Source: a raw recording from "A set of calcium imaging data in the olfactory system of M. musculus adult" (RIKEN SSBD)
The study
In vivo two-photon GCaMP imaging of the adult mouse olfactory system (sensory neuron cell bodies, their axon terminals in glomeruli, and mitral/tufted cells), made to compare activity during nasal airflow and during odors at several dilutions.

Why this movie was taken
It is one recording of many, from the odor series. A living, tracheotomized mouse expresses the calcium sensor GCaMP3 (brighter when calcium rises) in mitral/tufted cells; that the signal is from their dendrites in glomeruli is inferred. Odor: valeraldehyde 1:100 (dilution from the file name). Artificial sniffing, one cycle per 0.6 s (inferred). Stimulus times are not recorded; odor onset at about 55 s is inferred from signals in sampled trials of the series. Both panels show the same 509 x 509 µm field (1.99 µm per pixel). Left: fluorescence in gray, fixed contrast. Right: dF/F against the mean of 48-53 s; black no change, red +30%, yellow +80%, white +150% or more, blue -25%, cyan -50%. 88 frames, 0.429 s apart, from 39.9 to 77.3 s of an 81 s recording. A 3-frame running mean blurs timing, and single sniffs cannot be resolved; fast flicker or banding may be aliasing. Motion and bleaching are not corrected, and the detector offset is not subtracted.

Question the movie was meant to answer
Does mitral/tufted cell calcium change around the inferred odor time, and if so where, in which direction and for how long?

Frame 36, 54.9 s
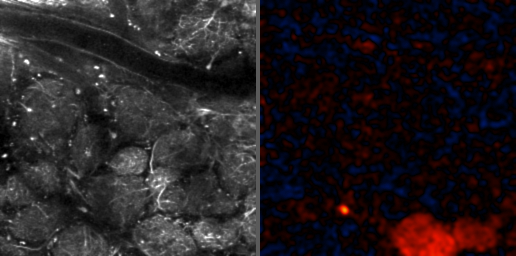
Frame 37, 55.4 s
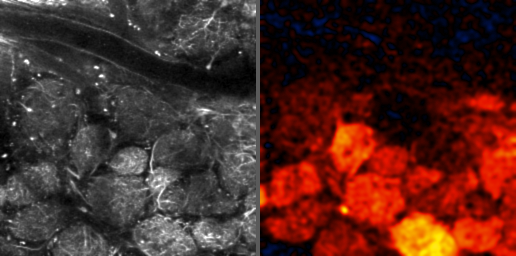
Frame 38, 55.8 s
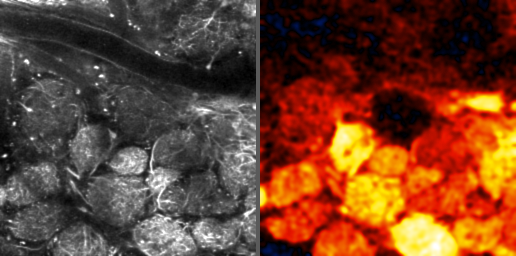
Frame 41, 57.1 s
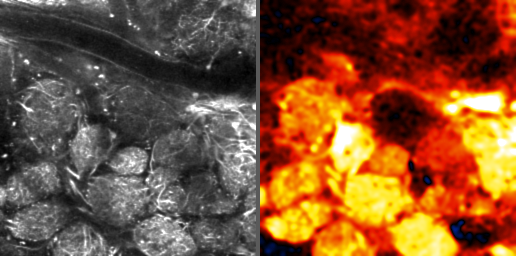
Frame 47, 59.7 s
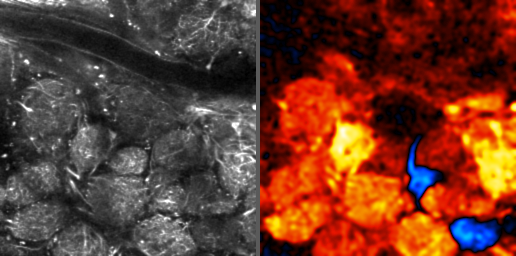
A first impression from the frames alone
Two glomeruli that are not adjacent flip together from strong excitation to lasting suppression, about 1.5-2 s after onset. Seen: both compartments rise with the others to about +60% by 56.2 s, are near reference at 57.1 s and clearly below it by 58.0 s. They stay at about -35 to -40% to the end, while glomeruli touching them remain excited. The switch is abrupt, nearly synchronous at two separate sites, and it interrupts a response instead of replacing it from the start. Inference: interneuron inhibition is the default reading. A second possibility is that the sensory axons feeding these glomeruli are very sensitive to valeraldehyde and stop firing at 1:100; olfactory sensory neurons are known to be able to enter depolarization block at high odor concentration. That would remove both odor drive and resting airflow drive, which would explain a fall below baseline, and the lower-right one was among the earliest responders. Against it, the strongest responder does not flip.

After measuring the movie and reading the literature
Odor switches two brain inputs on, then off
In one mouse smelling a strong odor, two odor-relay stations in the brain responded briefly in all three trials, then fell silent, lost the rhythm that normal airflow gives them, and stayed silent for about ten seconds after the odor seemed to end; the cause was not tested.

The deciding tests could not be run: sensory axons in the same glomeruli, weaker dilutions and drugs are all missing. The cause is therefore untested.

What is seen is solid within one mouse. Two glomerular regions, about 159 um apart, are first excited and then fall below rest in 3 of 3 trials. On a grid, 11-15 of 220-232 excited tiles flip per trial; all but one overlap the two regions, and 11 tiles repeat in all three trials. In the main movie they reach +84% and +76%, cross baseline near 57.1-57.2 s and settle near -50%, against 3% noise. Every pixel of both regions flips. Movement and saturation do not explain it. A simulated stop of activity at 56.2 s, blurred by indicator decay and the three-frame mean, crosses baseline when the data do, so activity probably ends after about two sniffs.

Before odor, both regions carry the sniff rhythm at 8-13 times noise in 6 of 6 region-trials. It drops from 0.13-0.17 to 0.007-0.034 during odor and 0.003-0.011 afterwards. A small rhythm remains during odor in several region-trials. The fall and the lost rhythm show silent M/T dendrites; they do not show whether sensory input or inhibition is responsible.

At the inferred odor end several glomeruli drop steeply, while these two show almost no step and stay low about 10 s. By the next trial they have recovered, if files are in order. This slightly favors lost excitatory drive by sensory adaptation, block or terminal depression (about 0.45) over bulb inhibition (about 0.40). Against it: the early rise of the lower-right region occurs in 1 of 3 trials only; the most excited glomeruli do not flip; only 12/32, 8/24 and 12/33 strongly airflow-driven tiles flip; and 17-20 other tiles become suppressed later, some only after odor end. Neighbours that remain excited could maintain inhibition. Depolarization block, the first reader's suggestion, cannot be separated from ordinary adaptation, and normal sensory neurons are reported to resist it.

The nearest opened paper, PMC8059884, already reports biphasic glomerular responses and adaptation at higher concentration. What may remain new is the lasting loss of airflow rhythm after a brief excitation. The probable source paper could not be read and may plot it. I call this a new case of a known kind.

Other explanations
1. Inhibition by bulb interneurons, feedforward or lateral; about 0.40. For: common; in mouse M/T glomeruli, suppression grows with excitation and nearly half have non-monotonic concentration responses, modelled by inhibition; some neighbours stay excited to the end here. Against: LR and CD show no step when many neighbours drop at the inferred odor end. RA becomes suppressed only after odor end (about -30%), which shows that lasting suppression here need not follow early excitation-to-suppression; both inhibition and after-odor adaptation could cause that.
2. Presynaptic GABA-B or dopamine inhibition of the terminals; about 0.1. Looks the same as the leading reading in these data.
3. Depolarization block of the M/T cells; about 0.04. Against: calcium falls below rest (inference).
4. Artefact; about 0.01. Against: fixed places, 3 of 3 trials, drift at most 0.3 px.

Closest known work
Nearest opened: PMC8059884 (passages). Mouse M/T dendrites, glutamate and calcium. Biphasic glutamate responses in 26/748 glomerulus-odor pairs; stronger adaptation at higher concentration; M/T suppression usually with reduced glutamate. Same: excitation plus suppression within one odor presentation. Left as possibly new: near-loss of airflow sniff rhythm after a brief excitation, lasting about 10 s past the inferred odor end; I did not find this in the passages read.
PMC11908152 (passages): non-monotonic M/T concentration responses attributed to bulb inhibition, stated not to be rapid adaptation; amplitude over concentration, not a switch in time.
PMC8474650 (passages): complex M/T output in 62/500 measurements, polarity change across repeated pulses in 18/500; the complex types were not seen in sensory input, although two input glomeruli were suppressed.
PMC7198493 (passages): OMP-lacking sensory neurons are silenced by sustained depolarization; heterozygous ones adapt but keep firing.
PMC7335155 (passages): suppression in sensory neurons, mostly of mixtures.
PMC6666444 (Lecoq 2009): not openable; strong peripheral adaptation at high concentration, known only from citation. It could already explain this.

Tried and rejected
Running mean, averaging or excerpt as the cause: simulation of an abrupt stop reproduces the timing, but in the data the sub-baseline level lasts about 20 s, far longer than a 3-frame mean (1.3 s) could create. The excerpt ends at 77.3 s, so full recovery is unseen. The aliased sniff rate is inferred from a 0.6 s cycle, and phase within a sniff cannot be recovered.
Movement, saturation, display scaling: rejected. The pictures are 8-bit and contrast-limited, without offset subtraction, so percentages are approximate.
Light from neighbours as the remaining rhythm: ring subtraction lowers it in most region-trials.
Early onset of LR as a sign of sensitivity: not repeated. LR and CD as glomeruli of one receptor: no support, pre-odor correlation LR-CD 0.59, 0.73, 0.62 against LR-MID 0.74, 0.69, 0.52 and LR-RB 0.40, 0.41, 0.61 (same filtering for all, correcting my earlier remark).
Strong airflow rhythm as a predictor of the flip: weak (tile correlation -0.26 to -0.37).

